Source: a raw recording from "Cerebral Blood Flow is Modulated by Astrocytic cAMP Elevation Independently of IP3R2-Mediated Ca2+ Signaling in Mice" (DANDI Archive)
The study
Astrocytes wrap the brain's blood vessels. The authors express bPAC, an enzyme that makes cAMP under blue light, in mouse cortical astrocytes, and ask whether raising astrocyte cAMP changes vessel diameter and whether this needs calcium release through the IP3 receptor type 2.

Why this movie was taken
It is one of many recordings, from the control group compared with bPAC mice. An awake 10-week-old female C57BL/6J mouse gets a 1 s blue-light pulse. Somatosensory cortex is seen from above by one-photon macroscope. A red calcium indicator in astrocytes brightens as calcium rises; vessels are dark and single cells are not resolved. Left: fluorescence, fixed contrast. Right: smoothed brightness change from the first 14 s (mid-grey none, white +20%, black -20%). The clip runs 0 to 89.4 s, 150 frames about 0.6 s apart, each averaging 3 raw frames, excerpted from a longer recording and downsized. Blue light is on from 14.2 to 15.2 s; the even flash then is light leaking into the camera. Motion and bleaching are uncorrected; blood volume, movement and bleaching also alter brightness. Scale is not recorded; the picture may be rotated or mirrored.

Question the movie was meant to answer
In a control mouse, does cortical astrocyte calcium fluorescence or vessel appearance change around a blue-light pulse, and if so, when and where?

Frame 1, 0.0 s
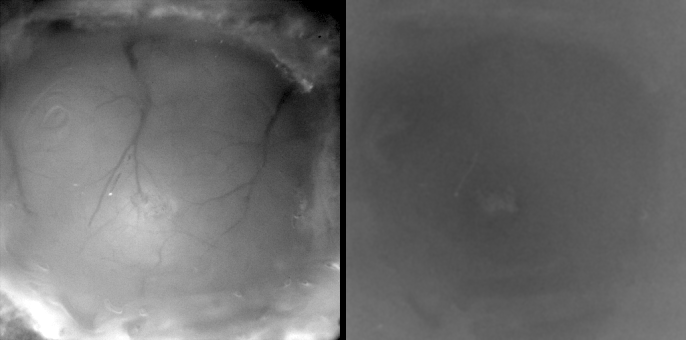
Astrocytes tile this patch of somatosensory cortex, and their endfeet sheathe its arterioles, capillaries and veins. The red indicator reports their pooled calcium, while the branching surface vessels appear dark because blood absorbs light and lacks indicator. In other work on awake mice, arousal and movement raise calcium across many astrocytes, with noradrenaline as a main drive (PMC10089924) and IP3 receptor type 2 on the endoplasmic reticulum as a main release route (PMC12293227). Astrocyte cAMP is a separate, slower noradrenergic messenger (PMC6981284) that may act on vessel tone. This control animal lacks the bPAC manipulation, so the coming pulse tests what blue light, and the awake brain's own fluctuations, do without light-driven cAMP production.

Before any light, the vessel trees are intact. The cortex is not at its baseline average: nearly the whole field sits several percent below the 14 s mean, about 7% in the cortex and 4 to 5% in the surrounding rim. Because the rim is also low, part of this deficit is probably optical. The extra cortical deficit could mean that astrocyte calcium is lower now than later in the baseline, or that blood volume is higher. A rough central patch, and a short thin line lying between two branches of the central tree, are slightly less dimmed; both could be material on the surface that adds steady light.

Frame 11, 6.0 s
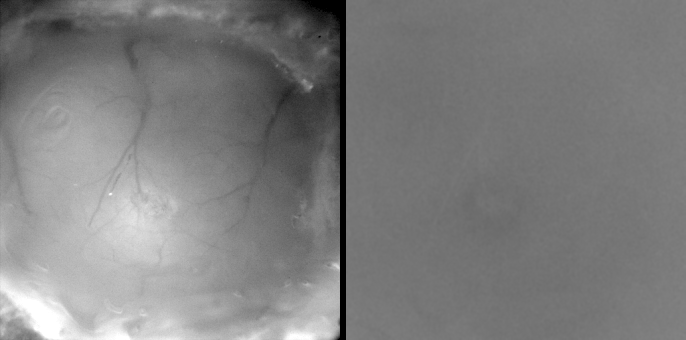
The cortex leaves its low state abruptly and more than 8 s before the blue light, so this is a spontaneous event. From 0 to 4.8 s brightness only flickers, 6 to 7.5% below baseline; by 6.0 s the cortex has risen to about 2% below the baseline mean, without a visible wave spreading from one site.

A synchronous rise in astrocyte calcium could do this: in other awake-mouse work, population astrocyte calcium follows arousal and noradrenaline within seconds (PMC10089924). Here neither arousal nor noradrenaline is measured. The cortex brightens more than the rim, so an even change of illumination cannot explain everything. Because the rim also rises, though, movement, focus or stray light may contribute, and a fall in blood volume could unmask fluorescence.

The thin line and central patch largely lose their contrast with the surrounding tissue, as expected if they add light that varies little. The vessel trees show no clear change in calibre yet.

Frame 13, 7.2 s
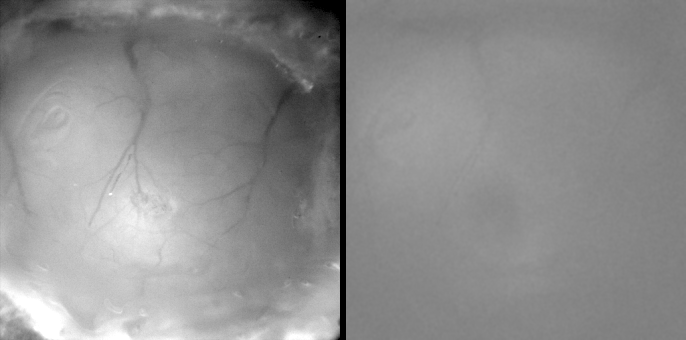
The cortex keeps brightening, passing its baseline mean by 6.6 s and reaching a few percent above it by 7.2 s, still 7 s before the blue light. This fits astrocytes across the field raising their calcium together, probably by release from the endoplasmic reticulum during spontaneous arousal. The rise is now uneven: it is strongest in the cortex on one side of the central vessel tree, near 5%, and under 2% on the far side and toward the rim.

The surface vessels now measure about 7% narrower than before the event, while the trunk of the central tree looks darker along its middle. Narrower but darker is what a sharper focus gives, so the brain has probably moved slightly toward the focal plane; a small constriction could add to it.

An oval surface feature in the brightest region changes shape as the signal rises, which also points to movement or a focus shift. Movement often accompanies arousal in awake mice, so the two explanations can coexist. The central patch brightens less than its neighbours, as a source of steadier light would.

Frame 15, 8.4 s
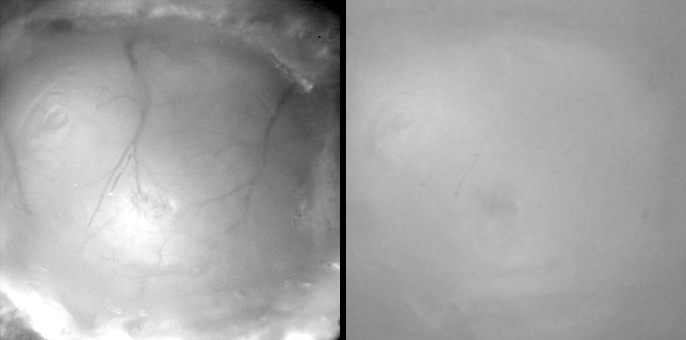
Astrocyte calcium probably continues to climb across the whole cortex, still nearly 6 s before the blue light. From 7.2 to 8.4 s the cortex rises in two similar steps from a few percent to roughly 8% above its baseline mean. The asymmetry has widened: cortex beside the oval surface feature stands near 11%, the far side of the central vessel tree near 7%, and the rim lower still. One field-wide event is therefore stronger in one region, as a shared drive such as noradrenaline would give if local responses or indicator levels differ; movement or blood loss from the field could add to it.

The surface vessels are now about 9% narrower than before the event. Focus may contribute, but the wide trunk narrows too and its total darkness falls, which sharpening alone would not do. Constriction is therefore plausible, and in other awake mice even an inert fluorophore brightens as vessels contract (PMC12119086). Less blood in the light path could thus supply part of this rise.

The short line beside the central branch and the central patch still lag, probably because they add steady light.

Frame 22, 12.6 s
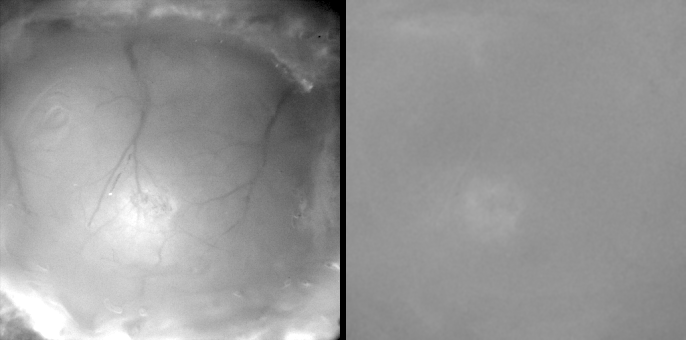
The cortex passes its maximum and falls back before any blue light, so the spontaneous event is a transient. It peaks around 9 s at about 9% above its baseline mean, still strongest beside the oval feature at nearly 13%, then fades across the field to about 3% by 12.6 s. Astrocytes are probably returning calcium to the endoplasmic reticulum and out of the cell as the release drive wanes; settling movement could contribute.

The surface vessels are narrowest at 9.6 s, close to 10% below their width before the event, and still about 7% narrower at 12.0 s. Their width mirrors the tissue brightness, so returning blood probably shares in the decline. In other awake mice, noradrenaline rises with arousal, and vessels can contract at the onset of running; neither is measured here.

The tissue around the central patch stands out as a bright halo from 10.8 s, because it stays elevated while its neighbours fall; the lagging core joins it by 12.6 s. Astrocytes there may clear calcium more slowly, but local blood or focus changes fit too. The dark and then pale lines that flicker along the central branches at 9.6 and 11.4 s come as the vessels shift sideways by a fraction of their width. The pulse will arrive on a falling baseline.

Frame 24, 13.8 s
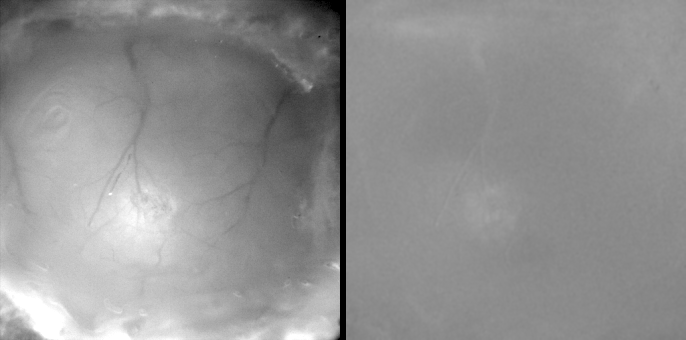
Astrocytes across the field are probably still lowering their calcium as the spontaneous event wanes, but the decline has slowed: the cortex slips only another percent or so and is still about 2% above its baseline mean just before the pulse. The cortex beside the oval feature, which rose most at the peak, is now among the lowest areas. That suits a larger, faster transient there, although local blood volume or settling movement could do the same. The tissue around the central patch remains the brightest, so its slow recovery persists.

The surface vessels are still about 6 to 7% narrower than before the event and slowly widening, so their recovery is already under way when the light arrives.

The central tree's trunk and branches turn pale along one side at 13.8 s, after being faint at 13.2 s. The branches have a darker flank on the other side and shift by about a twentieth of their width, so a brief sideways movement of the brain explains most of this, over vessels that are already slightly narrow. Because such lines come and go without blue light, similar lines after the pulse would not by themselves show a light response.

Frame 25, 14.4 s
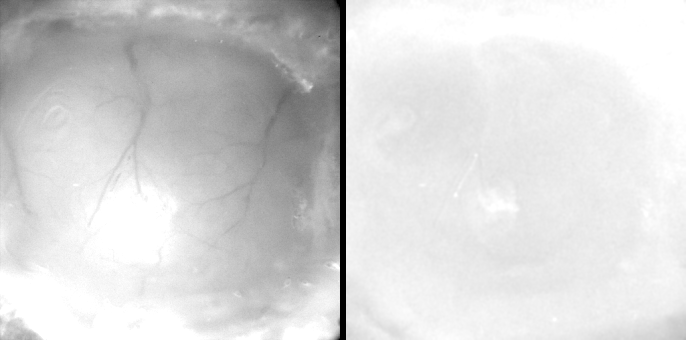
Astrocyte calcium cannot be read at this moment, because blue light is now on the cortex and leaks into the camera. Brightness jumps within one 0.6 s step to about 15 to 20% above the baseline mean across the tissue, and further over much of the rim. Astrocytes would not be expected to drive a rise that is larger outside the exposed cortex than within it. The central patch, the short line between the central branches and the oval feature also stand out, probably because they reflect or scatter more blue light, so they are not evidence of local calcium release.

The vessel trees keep their layout and show no step in calibre, although any early calcium or blood-volume change would be hidden. These astrocytes lack bPAC, so the light should not produce cAMP through it. In other work, blue light can itself brighten some red calcium indicators, though not all (PMC3586699), and can dilate vessels in anaesthetised mice (PMC5290324), so the frames after the pulse must be judged against both, and against the waning spontaneous event.

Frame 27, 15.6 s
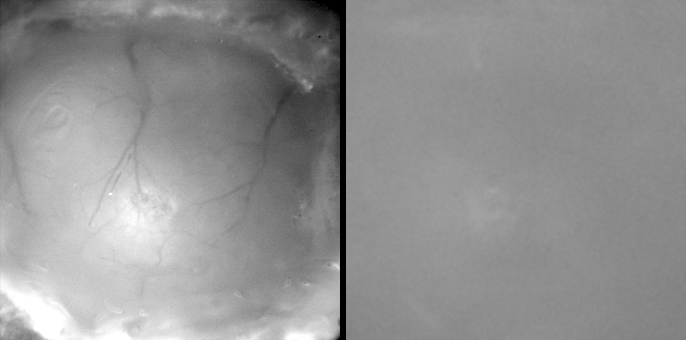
Astrocytes show no clear immediate calcium response to the pulse. With the light off by 15.6 s, the cortex is back to about 3% above its baseline mean, within half a percent of its level before the light. The intermediate level at 15.0 s, roughly 13% up, fits a frame only partly lit, so this rapid fall is the lamp going off rather than calcium clearance. The excess over the rim, oval feature and thin central line disappears with the light, supporting leakage as its cause.

Blue light can transiently brighten some red indicators, but any such effect left here is too small to separate from the waning spontaneous event. The tissue around the central patch remains slightly brighter, as it was before the pulse.

The surface vessels remain about 4 to 5% narrower than before the spontaneous event, a little wider than just before the light. That continues their earlier recovery, with no abrupt dilation. Calcium release and vessel responses can take seconds, so a delayed response remains possible.

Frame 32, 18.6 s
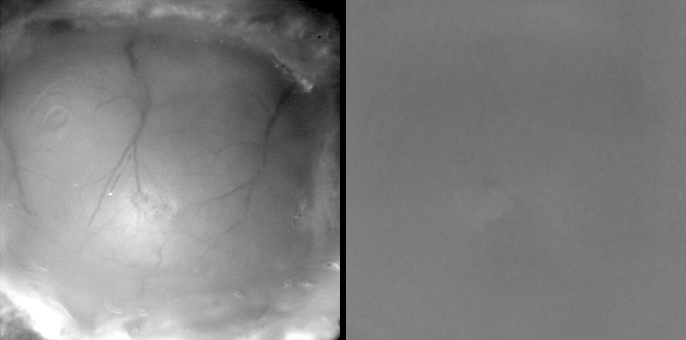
Astrocyte calcium is probably still falling back toward its level before the spontaneous event, with no sign of a delayed rise after the pulse. The cortex lingers 1 to 3% above its baseline mean until 17.4 s, crosses the mean just after 18.0 s, then drops sharply to about 2% below by 18.6 s. The event thus ends in two steps, a first fall before the light and a second beginning about 3 s after it, with a shoulder between. The present level is not necessarily below rest, because the baseline mean includes the spontaneous peak and the cortex began several percent lower.

The fall is nearly field-wide and slightly deeper in the cortex beside the oval feature. The surface vessels widen over the same seconds, from about 4% to about 2% narrower than before the event, so refilling blood probably darkens the tissue as well. Recovery after arousal explains that widening simply, but blue-light dilation could add to it, and timing after one pulse cannot separate them.

The tissue around the central patch loses most of its excess, so its slow recovery is finishing. The trunk's pale stretch fades by 17.4 s.

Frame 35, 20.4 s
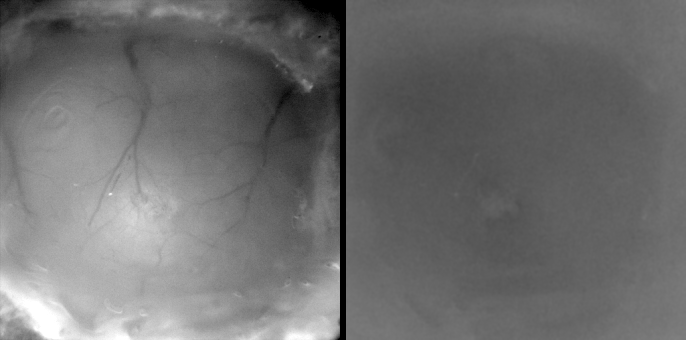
Astrocyte calcium probably completes its fall from the spontaneous event, returning the cortex to a level much like the one at the start. The cortex drops from about 2% to about 6% below its baseline mean, and nearly 8% beside the oval feature, most steeply up to 19.8 s and then more slowly. The rim falls less, so the cortical outline reappears, which dimming illumination alone would not explain.

The short line between the central branches and the central patch again dim less than their surroundings, as they did at 0 s. That recurrence before and after the pulse points to resetting rather than a light-induced undershoot. These structures probably contribute steady light that varies little with astrocyte calcium.

The surface vessels have regained the width they had at the start, so blood has probably refilled them as the tissue darkened. They show no overshoot, which would be expected of a strong light-evoked dilation, though a small one cannot be excluded. No delayed calcium rise appears.

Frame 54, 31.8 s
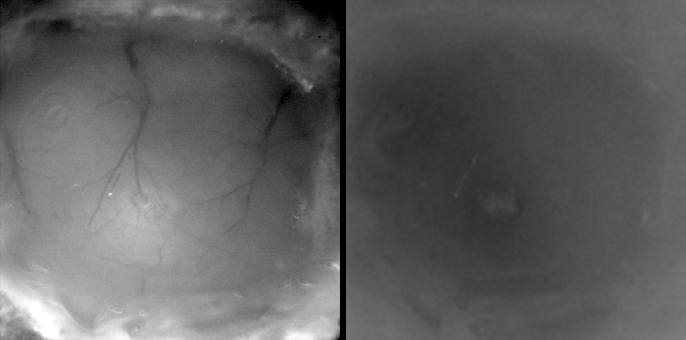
Astrocyte calcium may be settling to a lower level, or blood may be filling the cortex and absorbing more light, because the tissue keeps darkening. It falls from about 6% below its baseline mean to roughly 10%, fastest until about 24 s, then creeps down and nearly levels off by 28 to 31.8 s. It is now about 2% darker than at the start.

The deficit is deepest beside the oval feature, where the spontaneous rise was largest, and around the central patch; the far cortex and rim fall less. This pattern argues against dimming illumination alone. Post-arousal calcium undershoot or filling of unresolved small vessels could produce it, whether spontaneous or light-evoked, and bleaching may add to it.

The surface vessels stop widening by about 22 s, 1 to 2% above their width at the start, and then hold steady while the tissue still darkens. Resolved surface vessels therefore explain little of the late decline. The central patch and short line dim less, consistent with their steady-light contribution, and no delayed calcium rise appears.

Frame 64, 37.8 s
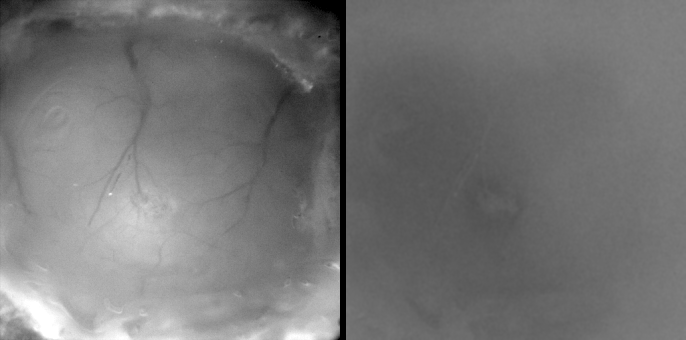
Astrocytes are probably starting a second field-wide calcium rise, about 21 s after the light ended. The cortex dips to about 10% below its baseline mean at 35.4 s, turns upward by 36.0 s and climbs steadily to about 4% below by 37.8 s, or 6% beside the oval feature and 3% on the far side. No front crosses the cortex, but the rim and far cortex lead the oval side by up to about half a second, the reverse of the first event. A recurring arousal drive explains another such rise more simply than a late light response, though one recording cannot exclude the latter.

The rim rises by at least as much as the cortex in places, so movement, focus or illumination could account for a good part. The finer central branch also begins to narrow, so less blood in the light path may add to it. This quick recovery shows that much of the earlier deficit was reversible, so bleaching cannot explain most of it.

The central patch and short line again lose contrast. At 37.8 s faint pale lines follow the central branches as these shift sideways by about a twentieth of their width, while the bright speck at the end of the short line hardly moves. The brain has probably slid briefly beneath surface material.

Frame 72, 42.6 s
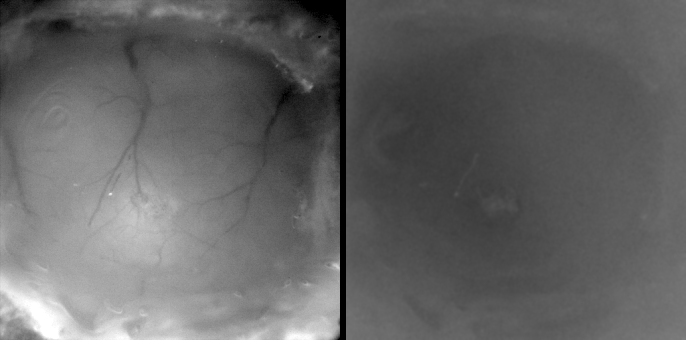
Astrocytes probably complete a second, shorter and smaller transient, though movement may account for much of it. The cortex climbs until 39.6 to 40.2 s, reaching about 2% below its baseline mean, begins falling by 40.8 s and drops to about 8% below by 42.6 s. The steepest loss, near 3% per second, matches the steepest part of the first event's decline; this event is shorter because it lacks the earlier shoulder. The speed therefore does not by itself argue against calcium clearance, but returning blood or a refocusing brain could share in it.

The finer central branch narrows by nearly 10% around the peak and widens again by 42 to 43 s, while the wide trunk hardly changes at the peak. Sharper focus would affect a thin vessel most, and the oval feature's changed shape also favours a focus shift; constriction limited to finer vessels would look similar.

The rim falls less than the cortex, so dimming illumination alone is insufficient. The central patch lags at the peak and, with the short line, stands out again as tissue darkens, as steady light would predict. The pale lines are gone by 39.6 s. This rise and fall, about 21 to 27 s after the pulse, still resembles spontaneous fluctuation.

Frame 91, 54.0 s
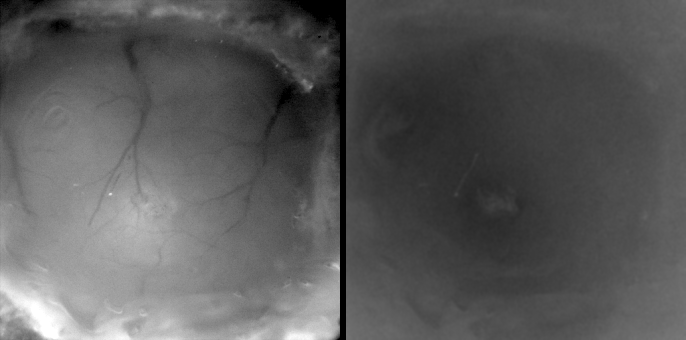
Astrocytes across the field probably stay quiet after the second transient, with calcium low or blood volume raised, and no third event begins. The cortex keeps darkening from about 8% to about 10% below its baseline mean by 45 s, then ripples by half a percent or so and holds near 11% below, reaching about 13% beside the oval feature and 12% around the central patch. The rim and far cortex fall less.

This fast fall followed by a shallow plateau resembles the decline after the first transient, which suits each event being followed by calcium clearance or slow vessel filling. The trough is slightly deeper than the one near 35 s, so bleaching or a slow optical drift may be adding a small persistent loss beneath the reversible changes.

The surface vessels finish regaining their width by about 43 to 44 s, and hold it through the plateau; blood returning to them fits the end of the fall but not the later, slower loss. The central patch and short line stand out steadily, as little-varying light sources would. Nearly 39 s after the pulse no delayed calcium rise clearly attributable to it has appeared.

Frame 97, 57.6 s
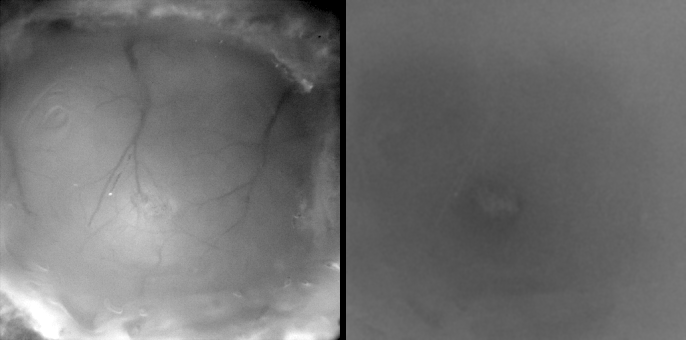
Astrocytes are probably entering a third field-wide calcium rise, about 40 to 42 s after the pulse. The cortex turns upward from 11% below its baseline mean just after 54.0 s, reaches about 9% below by 56.4 s, then brightens faster to roughly 6% below at 57.6 s. No front spreads from one site. A recurring arousal drive fits better than a response to one brief, distant pulse.

The rim above the cortex rises by as much, so movement, focus or illumination probably supplies a good share. The surface vessels begin to narrow again, by about 3%, so draining blood could also unmask fluorescence. Tissue beside the oval feature recovers strongly, while tissue around the central patch lags and is now the darkest, perhaps through slower calcium release or retained blood.

The short line nearly disappears as tissue brightens, and faint longer lines reappear along the central branches, as at 37.8 s. This suggests the same slight displacement recurs with each event.

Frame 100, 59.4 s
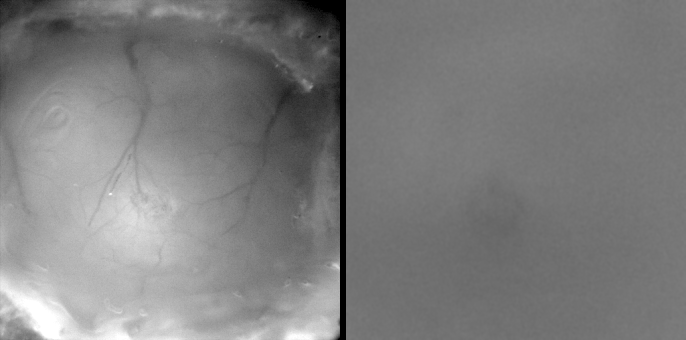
Astrocytes across the field probably carry the third calcium rise to near its earlier baseline, 43 to 44 s after the pulse. The cortex climbs from about 6% below its baseline mean to 4% below at 58.2 s and under 2% below by 59.4 s, slowing as it goes, when tissue beside the oval feature is only about 1% below. The rim now rises much less than the cortex, so the cortical outline fades. This makes an even illumination change less able to explain this phase than the onset, and suits a shared arousal drive on astrocytes.

The surface vessels narrow as the tissue brightens, by about 4% by 58.8 s, so less absorbing blood may contribute, as in the first event; sharper focus could share in the narrowing.

Movement still contributes: the oval feature changes shape again. The pale lines that sharpen along the central trunk and branches at 58.2 s and vanish by 58.8 s coincide with a sideways shift of the branches by about a twentieth of their width, so they mark displacement, separate from the slower narrowing.

The central patch loses its bright core and, with its surrounding tissue, remains darkest at about 3% below, lagging as in earlier events. Steady light there, or retained blood, could explain that.

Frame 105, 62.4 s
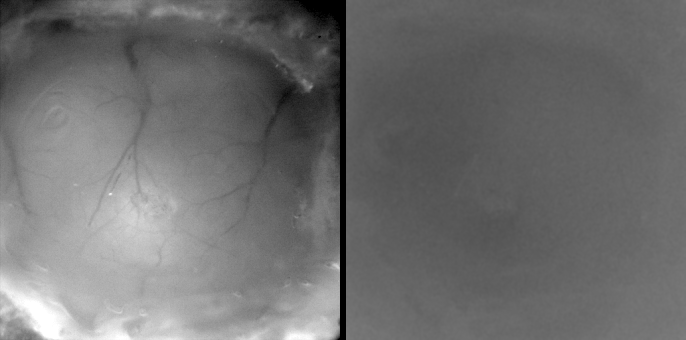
Astrocyte calcium probably peaks and starts falling in the third transient, about 45 s after the pulse. The cortex reaches roughly its baseline mean at 60.0 s, slips about 1% by 61.2 s, then drops faster, to about 3% below by 61.8 s and 7% below beside the oval feature by 62.4 s. The steepest loss, near 4% per second, matches the steepest steps of both earlier declines, so the three events end alike. Regaining the baseline mean shows that most of the preceding deficit was reversible, so bleaching contributes little.

The surface vessels are narrowest at 60.0 s, about 5% below their resting width, and have widened most of the way back by 62.4 s. Blood refilling them probably speeds the darkening, alongside calcium clearance; the brain settling back into position could add to it.

The steepest loss lies between the oval feature and the central trunk, with the far cortex and rim falling less, so dimming illumination alone does not fit. The central patch switches from darkest to slightly brighter than its immediate surroundings, again as steady light there would predict. Pale lines along the central branches flash at 60.0 s and largely vanish by 60.6 s, as the branches shift sideways and return.

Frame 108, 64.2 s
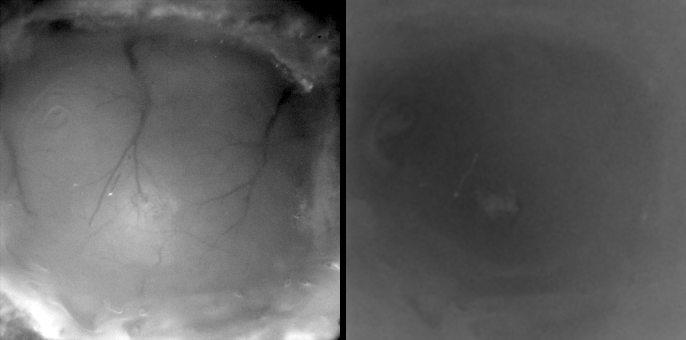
Astrocyte calcium probably continues to fall from the third transient, about 49 s after the pulse, while blood filling the tissue may deepen the darkening. The cortex between the oval feature and the central trunk drops from about 7% to about 12% below its baseline mean, in steps that shrink toward 64.2 s. This approaches the trough before the third event, so the system is largely returning to its earlier low state. The far cortex and rim lose less, which again argues against dimming illumination alone.

The surface vessels regain their resting width over the same two seconds. Tissue darkening and vessel widening thus end together, as expected if an arousal drive relaxes and releases both.

The short line, with a bright spot at its end, the central patch and now the oval feature's upper edge emerge as the tissue darkens. The same three structures stood out under the blue light, which strengthens the case that they add reflected or scattered light rather than local calcium; slight settling of the brain may also sharpen the oval edge.

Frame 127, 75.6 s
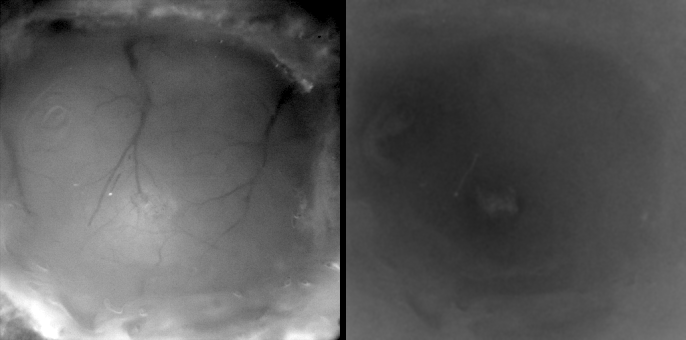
Astrocytes across the field probably stay quiet after the third transient, with calcium low or blood volume raised, and no fourth event begins by 75.6 s, about 60 s after the pulse. The cortex creeps down by only another percent or two, mostly before 72 s, then holds nearly flat. As after the first two events, a fast fall gives way to a shallow plateau, which suits calcium clearance followed by slow vessel filling.

The loss continues longest in the tissue around the central patch, which becomes as dark as the cortex beside the oval feature, or slightly darker. Local blood filling could do this. That tissue is also among the brightest cortex, so bleaching could add there if excitation is strongest. Each trough has been slightly deeper than the last, so a small persistent loss is plausible beneath the reversible changes.

The central patch and short segment stay visible as before. No delayed calcium rise attributable to the light appears, and no vessel resolvably changes calibre.

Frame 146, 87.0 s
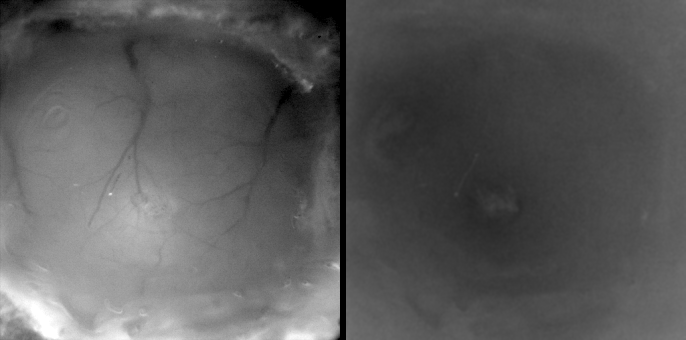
Astrocytes mostly remain in the quiet, low-signal state that followed the third transient, with calcium low or blood volume raised. The cortex lifts by only about 1 to 2% at 77.4 to 79.2 s, most noticeably beside the oval feature, then sinks back by 81.6 s and stays nearly flat. This could be a weak, aborted calcium rise, but a slight movement or a brief fall in blood volume would look the same, and it is far smaller than the three earlier events.

By 87.0 s the cortex is about as dark as at 75.6 s, marginally less so beside the oval feature. With no clear further decline over 11 s, bleaching must be slow here.

The central patch and short segment persist, and no vessel resolvably changes calibre. Nearly 72 s after the pulse ended, this control cortex has shown one large transient before the light and two smaller ones well after it. That pattern suits spontaneous fluctuation better than a light response, although one recording cannot rule out a small or delayed light effect.

